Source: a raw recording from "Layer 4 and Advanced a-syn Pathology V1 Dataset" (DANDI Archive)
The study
Alpha-synuclein preformed fibrils, which seed Lewy-like aggregates, were injected into mouse primary visual cortex (V1). Neuronal calcium was then imaged in vivo, in layer 4 at 3-6 months after injection and, in another mouse line, at an advanced stage of pathology.

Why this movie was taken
It is one of many recordings collected to follow V1 activity after injection; it was not chosen for what it shows and may be uneventful. Live Scnn1a-Cre:GCaMP8s mouse 1780, 4 months after injection; the file does not say whether it got fibrils or was a control. The run is labelled DG, read as drifting gratings; stimulus times are not stored. Two-photon imaging of GCaMP8s, targeted mainly to layer 4 excitatory neurons: it brightens when they fire and does not label aggregates. Left: fluorescence, fixed contrast. Right: same field, dF/F above each pixel's 30th percentile in this clip, 0% (black) to +90% (white); fine speckle is noise, embossed edges are tissue motion. Excerpt of raw frames 573-1172 of 1500 (10 Hz), 4 averaged per frame: 150 frames, 0.4 s apart, 0-59.6 s. Frames were rigidly aligned, smoothed and downsized; brief events are blurred. Scale and depth not recorded; the picture may be rotated or mirrored.

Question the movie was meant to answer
Which labelled cells, if any, change their calcium signal during this visual stimulation run, when, and how are any changes distributed over the field and in time?

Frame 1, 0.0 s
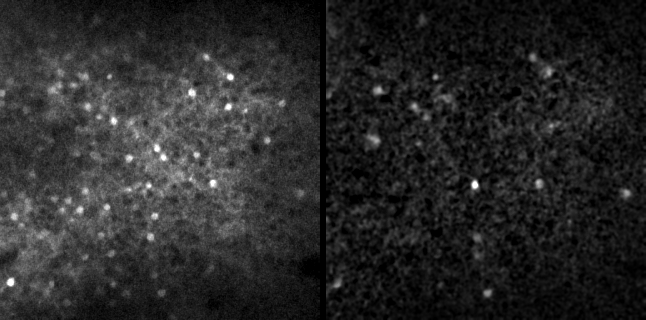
Layer 4 excitatory neurons of mouse V1 receive visual input from the thalamus and from one another, and they pass it mainly to layer 2/3. When one fires, calcium enters through voltage-gated channels, binds GCaMP8s and brightens the cell; as pumps clear the calcium, the signal falls over a fraction of a second to seconds. In healthy V1, drifting gratings drive cells selectively by orientation and direction, and mouse V1 mixes these preferences among neighbours, so a scattered, changing set of active cells is expected. The run probes whether such activity persists four months after injection, though this animal's treatment is unknown and aggregates are invisible here.

The population is sparsely active now. Dozens of somata stand out from a diffuse haze, probably dendrites, axons and out-of-focus cells, but only about a dozen are clearly above their own baseline. The strongest, below the centre of the field, is only moderately bright in raw fluorescence, while several of the brightest somata show little rise. Resting brightness therefore reflects expression, focus or sustained calcium as much as current firing. The active cells are scattered with no broad neuropil rise, which argues against a synchronous population event, but one frame cannot tie them to a grating.

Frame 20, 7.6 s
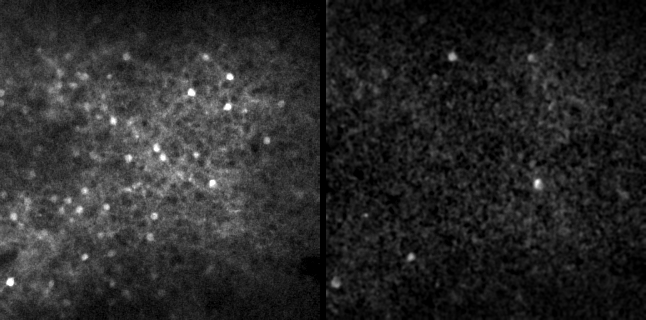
The active set turns over within seconds: most of the cells that were raised at the start return to baseline, and a few others fire in their place. The strongest starting cell stays high at 1.2 s, is much weaker by 2.4 s and is lost in the noise by about 5 s, as expected when spiking stops and pumps clear the calcium. A soma in the lower left is bright at 2.4 s, dimmer at 4.0 s, bright again at 5.2-6.4 s, then fading, which suggests repeated bursts. A cell near the upper edge jumps from near baseline within 0.4 s, stays at the display limit from 5.6 to 6.8 s and has dropped markedly by 7.6 s.

The soma right of centre dims and recovers twice: it is lost at 2.4-2.8 s, high at 3.2-3.6 s, lost again by 5.2 s and high once more at 7.6 s. Its bright neighbours hold steady, so calcium changes fit better than a focus shift. With its raised start, its peaks come about 4 s apart.

These staggered, scattered responses could reflect different grating preferences or spontaneous firing; without stimulus times neither can be assigned.

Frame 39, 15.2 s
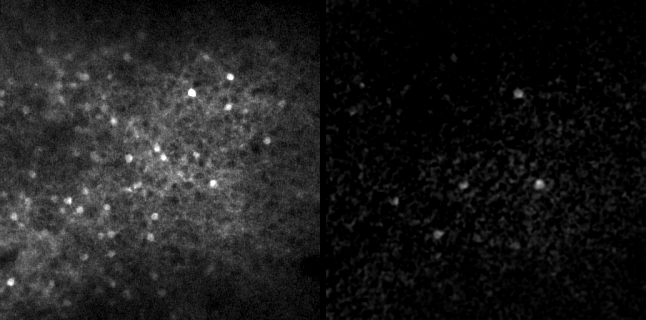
A small, changing group of layer 4 neurons keeps firing, and the soma right of centre fires repeatedly at an even interval. It is high at 7.6 s, nearly at baseline by 8.8 s, highest at 11.6 s, weak at 14.4 s and high again at 15.2 s. With its earlier peak near 3.6 s, its calcium returns about every 4 s, while the surrounding haze does not keep that interval. Several cells in this mouse's other drifting-grating runs also recur every 4 s, and none did in one spontaneous run from another mouse, so a repeating grating schedule is the likeliest pacemaker, though the stimulus times themselves are missing.

The bright soma above it peaks just before it, at 11.2 s, and is raised again at 15.2 s, yet it is also raised alone at 8.8 s, so the two may share some drive without being locked together. A neuron near the upper edge, still raised since its earlier burst, surges again at 12.4 s and is almost at baseline by 15.2 s. One in the upper left rises at 12.0 s, holds until about 13.6 s and fades, while several in the lower left are raised at 15.2 s. The faint field-wide haze fluctuates too, but motion or focus could cause that, so it is not good evidence of a network-wide event.

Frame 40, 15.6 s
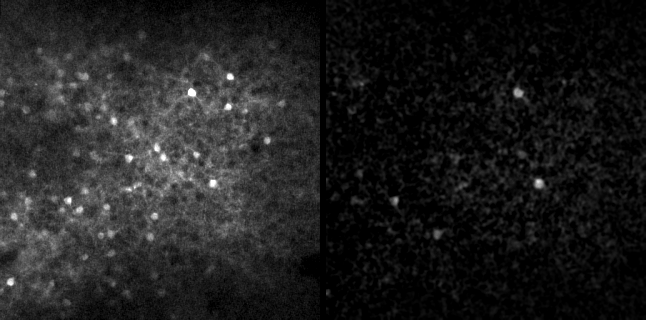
The two strongest neurons, the soma right of centre and the bright one above it, keep their calcium high together, and the upper one roughly doubles its rise within 0.4 s. Their shared elevation now spans at least two consecutive samples, so it is not single-frame noise. Probably both are still spiking, with calcium entering faster than it is cleared in the upper cell. Common visual drive or arousal could produce this without any direct connection.

Other cells follow their own course. A weakly raised soma just below and left of centre drops almost into the noise within 0.4 s. GCaMP8s can decay that fast after a brief burst, though slight tissue motion may contribute. Of the two active lower-left somata, one holds steady, and the other brightens and begins to show a faint process below it, so it has probably started to spike. A faint rise in a soma between the two strong cells is too close to the noise to call firing. Activity remains sparse, with no population-wide event.

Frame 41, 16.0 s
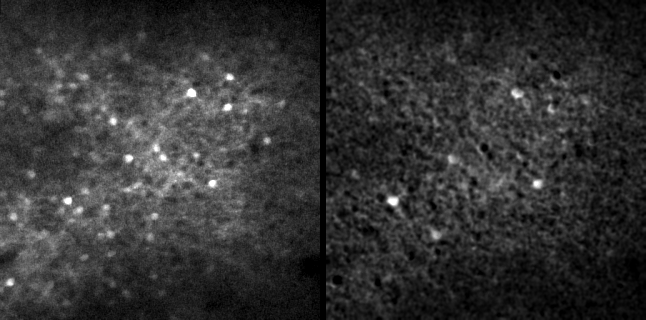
The lower-left neuron, already rising 0.4 s earlier, now fires strongly: its whole soma brightens to become the strongest response in the field, and it is plainly brighter in raw fluorescence too. Its lower-left neighbour rises with it, by more than the haze around it, so the two may share some drive. A soma just left of centre also climbs from near baseline. The two neurons that were strongest before stay high, so their calcium has not yet been cleared, and the soma right of centre reaches a new peak about 4 s after its last.

The surrounding haze rises at the same time, most clearly in the centre of the field. That may be shared synaptic activity in dendrites and axons, driven by a stimulus or by arousal. However, the tissue moves in this same interval: several somata shift slightly, paired bright and dark edges appear around them, and many dim cells blur. A depth shift could therefore raise the haze and change some somata. The mouse may have moved, which in other V1 recordings often accompanies arousal, but no behaviour is shown here. The dark spots near centre and at the upper right mark displaced cells, not silenced ones.

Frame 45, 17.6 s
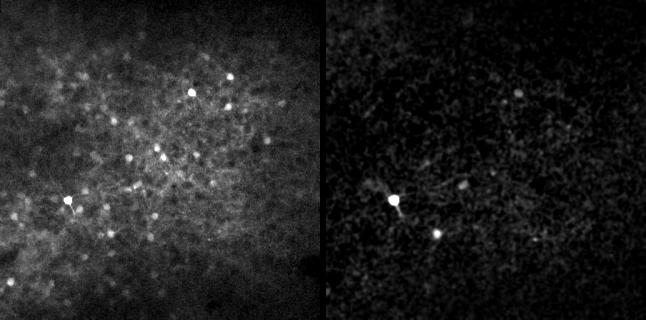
Activity shifts to the lower-left neuron, whose calcium stays very high while most other cells decline. Its soma reaches the display limit, so further growth cannot be judged, but 1.6 s of sustained signal suggests repeated spiking rather than one short burst. A process leaving the soma also brightens, with fainter strands toward the centre of the field. These are probably dendrites, where backpropagating spikes can open calcium channels, though a small depth change could help reveal them.

The other lower-left neuron rises by 16.4 s and is high again at 17.2-17.6 s after a dip, while a soma below and left of centre stays moderately raised. The soma right of centre drops sharply by 16.4 s and is near baseline by 17.6 s; its upper partner fades more slowly, again showing they are not locked together.

The soma just left of centre lost its rise by 16.4 s, so motion may explain that earlier "climb". The haze also falls, leaving no sustained network event.

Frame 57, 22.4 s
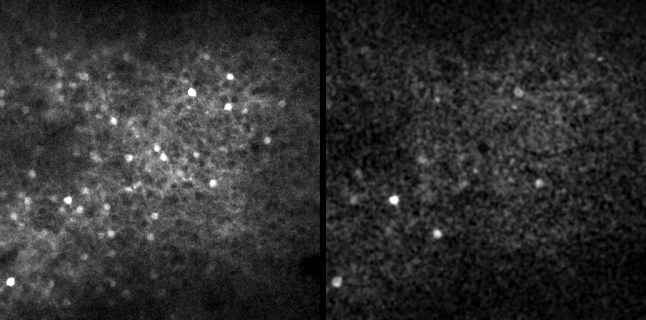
The lower-left neuron gradually clears its large calcium load, then fires again. It stays at the display limit until 20.0 s, about 3.6 s in all, falls to roughly half above baseline by 21.6 s and rebounds to the limit by 22.4 s. That slow fall probably reflects dwindling spiking plus clearance, since GCaMP8s usually decays faster after a short burst. The process beside it fades too. Its lower-left neighbour dips a little earlier, near 20.4 s, and strengthens again by 22.4 s, so the two may share some input.

Meanwhile, a neuron near the lower-left corner is recruited by 20.8 s, stays high for about a second and weakens by 22.4 s. Cells in the upper left rise modestly, one of them for nearly 2 s from 18.8 s.

The soma right of centre is raised at 20.0 s, again 4 s after its last peak, almost lost at 20.8 s and raised once more by 21.6-22.4 s. That second rise falls between two expected peaks, so this cell also fires off the beat.

Haze increases at 22.4 s while one soma near centre dips below baseline. A small focus shift could produce both, so neither demonstrates network activation or silencing.

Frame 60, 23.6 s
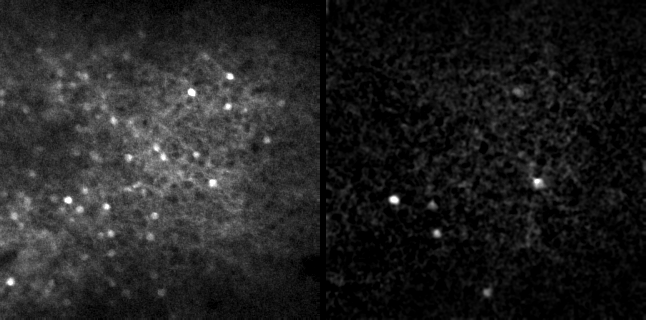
The bright upper soma and the soma right of centre now peak in sequence. The upper one surges by 22.8 s and has lost more than half its rise by 23.6 s, fitting a brief burst followed by calcium clearance. Its partner nearly loses its rise at 22.8 s, then brightens strongly at 23.6 s, close to 4 s after its 20.0 s peak. This opposite timing adds to the evidence that they are not locked together. Different grating preferences could explain it, as could independent bursts.

The strong lower-left neuron keeps its calcium high throughout, so it is probably still spiking. Its lower-left neighbour fades by 23.6 s, and the corner neuron drops into the noise by 23.2 s.

Two somata newly rise at 23.6 s, one between the lower-left pair and the centre, the other near the lower edge. They may be firing, but several dim somata fade and the haze falls over the same interval. A small depth shift could therefore contribute, and that haze drop is not evidence of network silencing.

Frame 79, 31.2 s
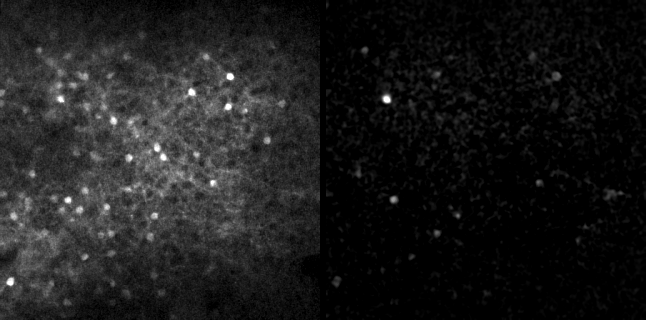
Firing passes through a changing set of layer 4 neurons, and several of the established ones burst again. The soma right of centre peaks at 24.0 s, falls by 24.8 s, then surges to the display limit at 27.2-28.0 s. A thin process below it brightens too, as it did faintly at 23.6 s, so it is probably this cell's dendrite carrying spike-driven calcium. The soma is at baseline by 30.0 s and starts to rise again at 31.2 s. Its two peaks keep roughly to the 4 s interval, with smaller rises between them.

The strong lower-left neuron sinks to a weak rise near 26.8 s, is at the display limit from 28.4 to 29.6 s and then declines. Its lower-left neighbour is already very bright by 26.8 s, so their bursts overlap but start apart. The lower-left neuron that fired at 2-6 s flares again at 29.6 s. An upper-left neuron is recruited last, climbing from 29.6 s and bright at 31.2 s.

The lower-edge soma peaks at 24.4 s despite low haze, supporting real firing. Haze comes and goes from 26.0 to 28.8 s, perhaps from shared synaptic activity or focus, and is gone by 30.0 s while several somata stay high.

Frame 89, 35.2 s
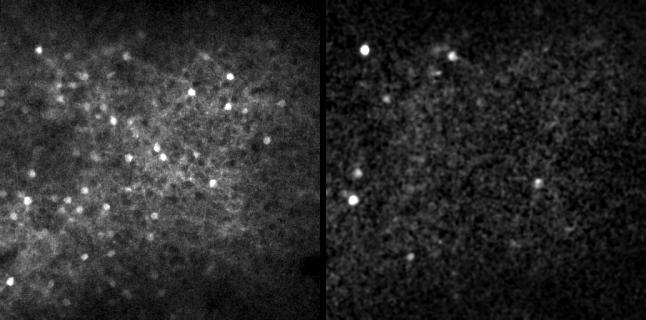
Layer 4 firing passes to a new set of neurons, led by cells in the upper left and along the left side. The upper-left neuron recruited at 31.2 s declines slowly to about half its peak by 35.2 s, which suggests tapering spiking as well as calcium clearance. A neuron along the upper edge and the lower-left neuron that fired at 2-6 s and 29.6 s surge by 33.2 s. Tissue motion coincides, but both stay raised at 34.0 s as the edge artefacts lessen, so firing is likely. The lower-left response then fades while the upper-edge one persists.

The neuron nearest the upper-left corner climbs in steps, reaching the display limit at 35.2 s. A left-side neuron instead jumps from near baseline within 0.8 s, as expected from a strong, fresh burst. The soma right of centre peaks at 32.0 s, is lost by 33.2 s and returns at 35.2 s, close to its usual 4 s interval.

Haze rises at 35.2 s, perhaps from shared synaptic activity or focus, but most somata do not join these strong responses.

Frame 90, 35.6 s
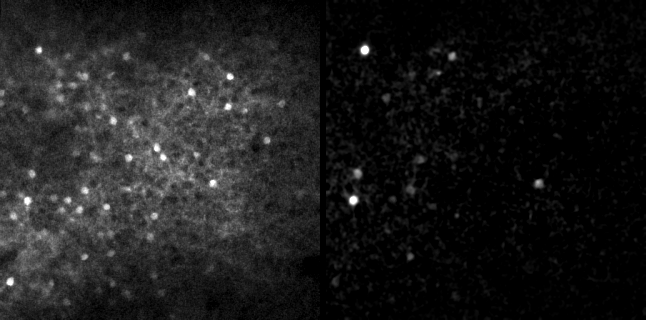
The strongly active neurons keep their calcium high while the surrounding haze collapses within 0.4 s, so their firing does not depend on whatever raised the field as a whole. The neuron nearest the upper-left corner and the left-side neuron both stay at the display limit, and the soma above the latter stays raised. The soma right of centre also holds most of its rise, perhaps slightly lower. Continued spiking probably sustains these signals, although calcium left from recent bursts would contribute.

The upper-edge neuron fades clearly, but some of that loss may belong to the general drop. Two dim somata left of centre stand out against the darker background, with a thin strand between them that may be a process. They could be starting to fire weakly, but a small depth shift could also reveal them.

The haze falls even at the sparsely labelled margins, which makes focus or overall brightness a likelier cause of the 35.2 s rise than shared synaptic activity.

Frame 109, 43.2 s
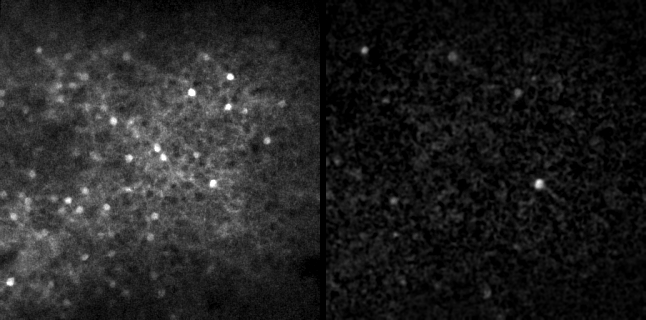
Layer 4 firing moves from the left side of the field to the bright upper soma and then to the soma right of centre. The left-side neuron falls from the display limit to a faint rise by 39.2 s and is then lost, while the neuron nearest the upper-left corner stays very high until 38.8 s and tapers to a moderate rise. Both declines last seconds, so dwindling spiking probably adds to slow clearance.

The upper soma surges by 39.2 s, stays high through 42.0 s and is weak at 43.2 s. The soma right of centre has lost its rise by 36.8 s, manages only a weak one at 39.2 s and is bright again at 43.2 s. It therefore keeps its roughly 4 s interval but responds with very different strength, as expected if successive gratings differ in direction, though variable excitability could do the same. Each soma brightens with a thin adjoining process, probably a dendrite carrying spike-driven calcium.

The strong lower-left neuron fires again from about 39 s, peaking near 41.6 s, and the lower-left neuron that fired at 33 s rebounds briefly at 37.6 s. The two dim somata left of centre do not build up, weakening the suggestion that they were starting to fire. Haze swings without matching these responses, again favouring focus or overall brightness.

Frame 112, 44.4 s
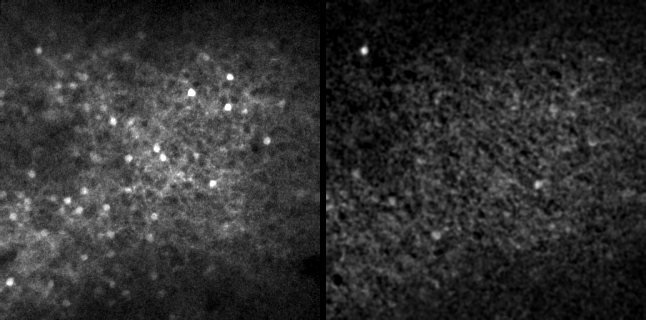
The soma right of centre is winding down its burst while the neuron nearest the upper-left corner fires again. The right soma's calcium falls from a strong to a moderate rise over 1.2 s, starting before the tissue shifts, so calcium clearance with little new spiking is likely. Its thin process is already lost by 43.6 s, perhaps because a thin dendrite clears calcium faster, although noise could hide it. The corner neuron was already raised at 43.2 s. It dips slightly at 44.0 s and is strongest at 44.4 s.

Haze rises abruptly at 44.4 s across the densely labelled tissue, while the upper margin brightens only about half as much. Unlike the 35.2 s rise, which was nearly uniform, this leaves room for shared synaptic activity in dendrites and axons. A dark, displaced-cell artefact near the lower-left corner shows simultaneous motion, however, so a depth shift remains possible. The lower-left neighbour of the strong neuron also brightens abruptly in this frame, so its firing is uncertain.

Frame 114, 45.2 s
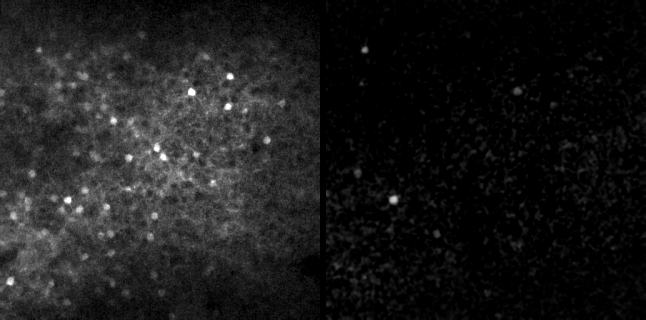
The strong lower-left neuron starts a new burst as two earlier responses wind down. Its soma is clearly raised by 44.8 s and holds that level at 45.2 s, even though the haze around it is falling, so calcium entry from fresh spiking is the likely cause. The bright upper soma rises modestly at 44.8 s and slips back by 45.2 s, while the soma right of centre falls almost to baseline by 44.8 s and is lost by 45.2 s. The neuron nearest the upper-left corner steadily loses its rise, as expected when calcium clearance outpaces new entry.

The lower-left neighbour, doubtful at 44.4 s, remains raised but fading through 45.2 s, so that earlier rise was probably real firing.

The haze collapses within 0.8 s, and the displacement artefact near the lower-left corner disappears by 45.2 s. Their shared ending favours movement or focus over shared synaptic activity, without excluding movement-linked arousal.

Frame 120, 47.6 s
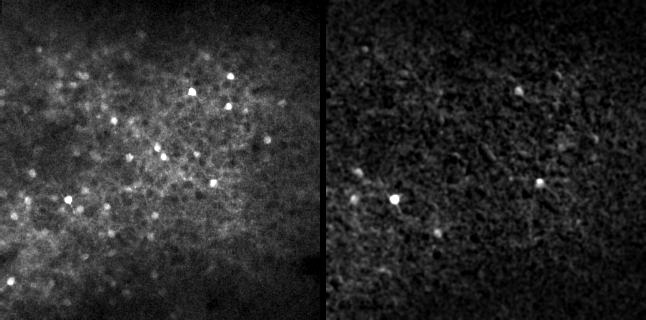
The strong lower-left neuron turns its new burst into sustained firing. Its soma is near the display limit by 45.6 s and at it from 46.4 s onward, while a thin process below it stays visible, as expected if repeated spikes invade a dendrite. The bright upper soma surges at 45.6 s, partly falls, and rises again at 46.8 s, suggesting two bursts. The soma right of centre joins only at 47.2 s and is strong by 47.6 s, again about 4 s after its last burst began. The upper soma is still moderately raised then, so the two do not strictly alternate.

Two left-side somata strengthen from 46.8 s, one above the other, so they may share some input. The neuron nearest the upper-left corner fades.

A short, branched structure right of centre lights up at 46.0-46.8 s without an obvious soma. It may be an active dendrite of an out-of-focus cell, or a process shifted into focus. Haze reaches even the sparsely labelled margins by 47.6 s, so it is poor evidence of network activation.

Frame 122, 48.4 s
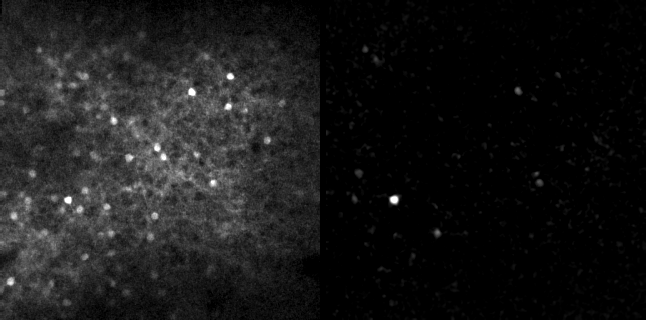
The strong lower-left neuron probably keeps spiking while most other active neurons lose calcium. Its soma has now been at or near the display limit for almost 3 s, although its true peak is hidden there. The thin process below it is still faintly visible at 48.0 s and gone by 48.4 s, perhaps through faster clearance in a thin dendrite, or because the overall signal drops.

The soma right of centre ends a short burst, holding much of its rise at 48.0 s and then dropping to a weak one. The two left-side somata fade together from 48.0 s, consistent with some shared input, and the upper soma declines as well.

Haze collapses even at the sparsely labelled margins, so a focus or brightness change exaggerates these declines. The strong right-hand fall appears to exceed that background loss, which favours real calcium clearance. A weak response near the upper-left corner persists despite the drop, so that cell may still be active.

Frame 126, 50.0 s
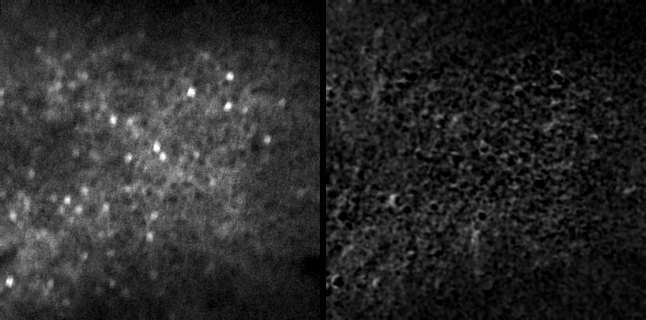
Layer 4 firing falls to one of its sparsest levels so far, and the strong lower-left neuron, the last clearly active cell, begins to clear its calcium. Its soma is still near the display limit at 48.8 s, then dims through 49.2 and 49.6 s. The tissue is still steady, and the background recovers slightly at 49.6 s, so the decline is probably real: spiking slows and pumps remove calcium faster than it enters. The soma right of centre is back near baseline by 48.8 s and the upper soma by 49.2 s. The weak response near the upper-left corner also almost vanishes by 48.8 s, so that cell probably did not keep firing strongly.

At 50.0 s the tissue moves abruptly, probably because the mouse moved. Somata smear, many dim ones blur away, and dark holes appear where cells were displaced, not silenced. The field-wide haze is therefore poor evidence of network activation, although movement-linked arousal remains possible. The lower-left neuron's remaining signal cannot be judged in this frame.

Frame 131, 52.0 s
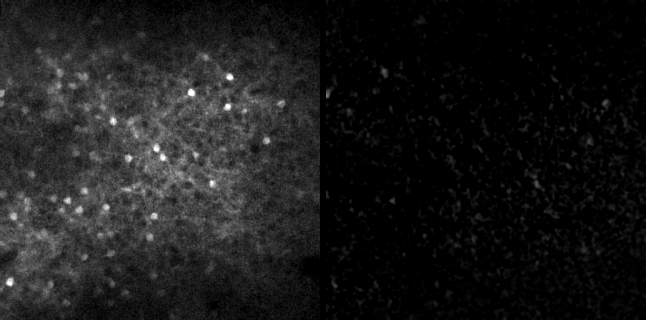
The strong lower-left neuron finishes clearing its calcium, and layer 4 firing reaches its quietest stretch yet. Once the tissue settles at 50.4 s, its soma is round again and still moderately raised. The rise then fades through 51.2 and 51.6 s to a remnant at 52.0 s. This slow tail probably reflects a few last spikes plus clearance after several seconds of heavy firing. The dark holes vanish within 0.4 s as the somata return to place, confirming displacement rather than silencing.

The soma right of centre fires a weak, brief burst: it rises from 51.2 s, peaks at 51.6 s, 4 s after its last peak, and is already falling at 52.0 s. It thus keeps its interval while most other cells are quiet, with a faint elongated rise beside it. A soma near the right edge is raised at 50.4 s, dim at 50.8 s and raised again at 52.0 s; either brief firing or small depth shifts could explain this. Faint lower-edge responses at 50.4 s do not last. If movement caused arousal, it recruited no sustained population response here.

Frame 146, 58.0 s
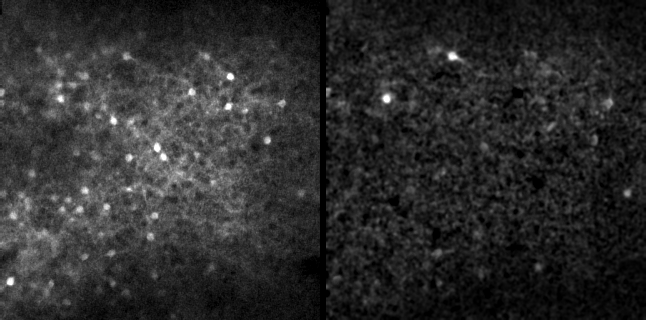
Layer 4 leaves its quiet stretch through a few separate cells rather than a sustained population burst. At 53.2 s more than a dozen scattered somata brighten weakly for about 0.4 s, a central one most clearly. Haze is almost absent then, so brief shared drive is possible, but a small depth shift could also do this. The soma right of centre is at baseline by 52.4 s, modestly raised at 55.2-56.0 s, peaking 4 s after its last small burst, then fades. The central soma rises modestly with it, so the two may briefly share drive.

A neuron near the right edge is raised from 56.0 s onward. An upper-left neuron brightens by 56.8 s, when haze is almost absent, and approaches the display limit by 58.0 s, so sustained or renewed spiking is likely. Another near the upper edge surges between 56.8 and 58.0 s with a short adjoining process, probably a dendrite carrying spike-driven calcium.

Haze at 58.0 s reaches sparsely labelled margins while several bright somata dim below baseline. A depth shift fits this mixture better than network activation with selective silencing, though the strongest responses far exceed the haze.

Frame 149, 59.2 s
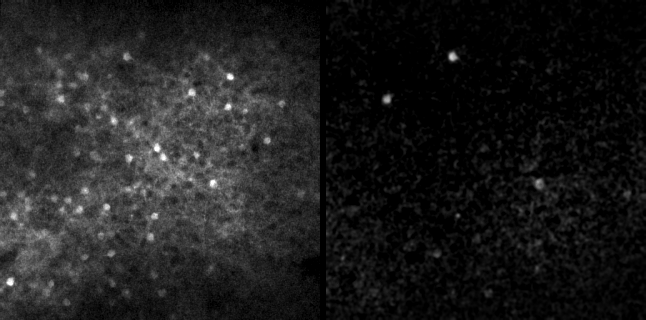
The soma right of centre probably begins a fresh burst as two neurons in the upper field wind down theirs. It is below baseline through 58.4 s and near baseline at 58.8 s, together with other dimmed somata, so restored focus explains that first step better than firing. By 59.2 s it alone among them rises clearly above baseline, while the surrounding haze stays low, so calcium entry is the likelier cause of the second step. The rise comes when its 4 s interval would predict one.

The upper-edge neuron stays at the display limit through 58.4 s, when its process is visible over its greatest length, supporting a dendrite carrying spike-driven calcium. That process then shortens, and the soma dims by 59.2 s. The upper-left neuron declines from 58.8 s, and the right-edge neuron falls to a weak rise. The haze's collapse within 0.4 s exaggerates these falls, but both upper neurons remain well above it. Activity therefore stays sparse, with no population-wide event.

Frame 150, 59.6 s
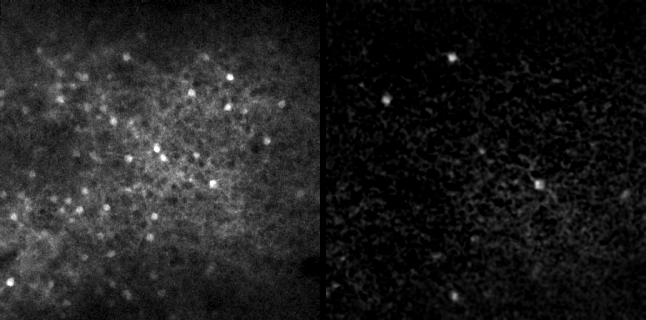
The soma right of centre strengthens its burst, and its calcium signal now extends into probable dendrites. The soma brightens clearly within 0.4 s, supporting the fresh spiking suspected at 59.2 s, and does so 4 s after its previous peak. A thin, forked process emerges above it where there was only a faint patch before, with a weaker strand below. Backpropagating spikes or local synaptic input could raise dendritic calcium this way, although a slight focus shift may sharpen the fork.

A neuron near the lower edge jumps from near baseline and also brightens in raw fluorescence, so it has probably just fired. Weaker rises in a central soma and one near the right edge are less certain. The two upper neurons hold their rise well above baseline, so their calcium is not yet cleared.

The clip therefore ends with sparse, mostly staggered firing, in which one cell has returned about every 4 s throughout. That cell is probably following the gratings; the other responses cannot be assigned without stimulus times, and without treatment identity no pathological change can be established.

